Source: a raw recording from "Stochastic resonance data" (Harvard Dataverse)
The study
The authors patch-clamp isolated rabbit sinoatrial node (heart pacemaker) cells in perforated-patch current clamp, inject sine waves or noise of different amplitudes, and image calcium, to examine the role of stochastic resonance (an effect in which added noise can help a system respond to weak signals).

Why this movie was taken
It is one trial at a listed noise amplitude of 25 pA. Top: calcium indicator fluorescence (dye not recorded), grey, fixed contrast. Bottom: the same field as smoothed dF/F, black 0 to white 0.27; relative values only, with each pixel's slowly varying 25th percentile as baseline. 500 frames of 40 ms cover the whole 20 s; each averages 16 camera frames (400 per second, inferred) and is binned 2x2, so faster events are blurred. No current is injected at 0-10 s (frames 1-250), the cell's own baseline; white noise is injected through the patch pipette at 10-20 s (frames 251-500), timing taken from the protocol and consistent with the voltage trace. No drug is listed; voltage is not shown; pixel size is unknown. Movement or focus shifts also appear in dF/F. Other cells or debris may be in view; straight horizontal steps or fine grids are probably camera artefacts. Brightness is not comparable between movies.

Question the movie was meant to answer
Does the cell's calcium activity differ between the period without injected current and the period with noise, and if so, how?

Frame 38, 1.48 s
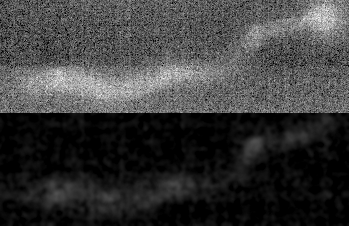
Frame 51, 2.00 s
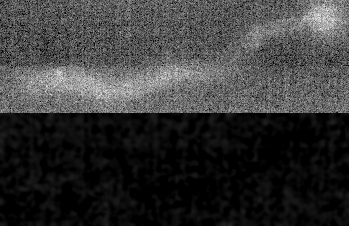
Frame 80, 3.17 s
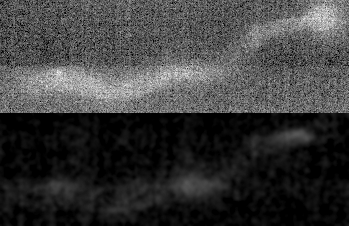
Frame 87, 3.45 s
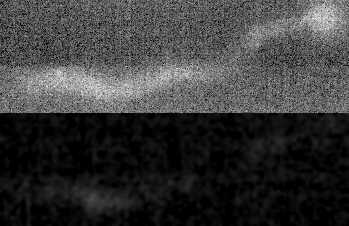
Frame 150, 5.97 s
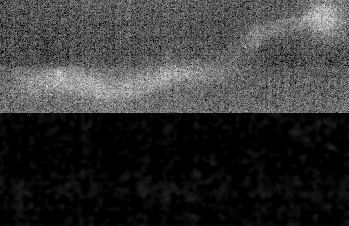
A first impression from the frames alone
One segment rises weakly or late and clears last, as expected if it holds the nucleus. Seen: this segment usually holds the last trace (1.76, 3.45, 11.02, 12.30, 14.39 and 18.36 s). The same place is a relative gap in the early rise at 14.07 s and a dip at 15.55 s, and it often peaks lower. Weak or late entry together with slow exit is more specific than slow clearance alone. Known: in heart cells nuclear calcium tends to lag cytosolic calcium, peak lower and decay more slowly, because calcium enters and leaves by diffusion. Inference: the segment may contain the nucleus; sparse SERCA or exchanger, or thickness, could do the same. Exceptions: it was not last in the first beat and it rose strongly in the last.

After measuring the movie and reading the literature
Slow-clearing calcium patch, probably the cell nucleus
In all 8 complete beats of this heart pacemaker cell, one small patch lost its calcium later than the rest while filling at almost the same moment; four other recordings have a similar patch, most simply explained by the nucleus, which was not stained.

What is untested comes first: nothing here marks a nucleus, a pump or an exchanger. The movie can show where calcium lingers, not why.

Seen. When this cell fires, calcium rises almost everywhere together and is then removed. In all eight complete beats, the segment at x=85-105 kept the largest fraction of its peak. When the patch was chosen on half the beats and timed on the other half, it reached 20% of peak 67±10 ms after its surroundings, in 8 of 8 beats. Its decay has a fast part like the rest of the cell and a slow part of about 180-190 ms. Movement along image gradients explains 8% of the tail pattern. Frame averaging and binning blur every place alike, so they cannot pick out one patch; a spatially adaptive filter by the depositors is not excluded.

The reader's second half, weak or late entry, is mostly not borne out. The gaps at 14.07 and 15.55 s are visible but ordinary once each segment is scaled to its own peak. A small lag may exist: 1.6±0.8 ms in fixed boxes, 4.1±1.1 ms and 8 of 8 positive in the held-out patch. Both are far below the 40 ms frame. Other recordings give lags of both signs.

Repeats. Four of five other recordings have such a patch, late to clear in 61 of 61 scored beats, making 69 of 69 with this one. The fifth, 588, could not be tested. Against a clean picture, some cell ends are also slow, the per-beat slowest bin is often an end, and peaks there are not lower.

Inferred. A nucleus sandwiched in cytosol would give a slow component on top of a normal fast one, and would recur as one main patch. Three patches lie near mid-cell; this one and that of 596 do not. Cytosol could hide a slow nuclear rise, but the near-absence of delay also fits locally sparse calcium removal or thickness. I put the nucleus at about 70%.

Print. The text read in the source paper concerns firing and noise; keyword searches found nothing on nuclear calcium. Slow nuclear calcium is established in rat ventricular cells (PMC6373492). My searches found no nuclear kinetics in rabbit pacemaker cells, but covered only open titles and abstracts. What remains is a probable, unstained example in another cell type, and a warning that late local-release detection may pick up this tail.

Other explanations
1. Cytosol poor in SERCA or sodium-calcium exchanger: about 15%. For: slow exit with almost no late entry is what weak removal alone predicts, and peaks are not lower in the other movies. Against: the fast component stays as fast as elsewhere in this cell, and one dominant patch recurs in five recordings. Not excluded.
2. Thickness or geometry (low surface-to-volume): about 8%. For: patches in 606 and 596 lie at a bright or thick part, with peak 1.34 of median in 596. Against: in 607 the bright stretch at x 45-75 clears fast.
3. Contraction, movement or focus: about 3%. Against: gradient-shift fit explains 8%, no positive/negative pair in the y profile. Focus change was not tested separately.
4. Late local calcium releases: about 2%. Against: smooth decline at one place on every complete beat; diastolic variability there is not raised.
5. Debris or trapped dye: about 2%. Against: no distinct object in the baseline image at the patch. For: a bright blob lies near the patch in 576.

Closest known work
Nearest: PMC6373492 (opened, passages). Rat ventricular myocytes, confocal: nuclear transients are delayed and decay more slowly (before isoproterenol, tau 773 against 416 ms; time to peak 187 against 43 ms). Same: slow exit in a compact region. Differs: visible nuclei, large entry delay, ventricular cells. Left as new: only a probable, unstained instance in rabbit pacemaker cells, without a comparable entry delay.
PMC10705675 (opened, passages): rat ventricular trace described as somewhat smaller, delayed and much slower in the nucleus; also studies atrial cells.
PMC5500000 (opened, passages): 2D fluo-4 imaging of rabbit pacemaker cells; names nuclei as a source of heterogeneous indicator fluorescence. No nuclear kinetics in the passages read.
PMC4353302 (opened, passages): mouse pacemaker cells with centered single nuclei; anatomy only.
PMC4313601 (opened, passages): rabbit pacemaker transients, monoexponential decay.
PMC6121616 (opened): no match for nucleus terms.
PMC4405540 (not opened; abstract): nuclear transients in neonatal mouse cardiomyocytes.

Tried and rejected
The dF/F panel was not used for kinetics (moving baseline, clipping). In 576 a pre-beat baseline gave negative ratios; redone with lowest-frame baselines. 606 failed on a file name and was redone. A check's "nb 25" is a trace length, not a beat count, and its 576 and 606 traces include following beats, so neither is cited. Diastolic variability at the patch (8.2-8.7) is only slightly below most neighbours and equal to x=120-140, so nuclear exclusion of local releases is undecided. The post-peak excess over scaled flanks cannot separate slow entry from slow exit. Per-beat argmax over coarse axis bins was not always the patch in other movies because end bins competed: patch bin in 6 of 18 (606), 2 of 6 (590), 3 of 5 (596), about 27 of 33 (576).

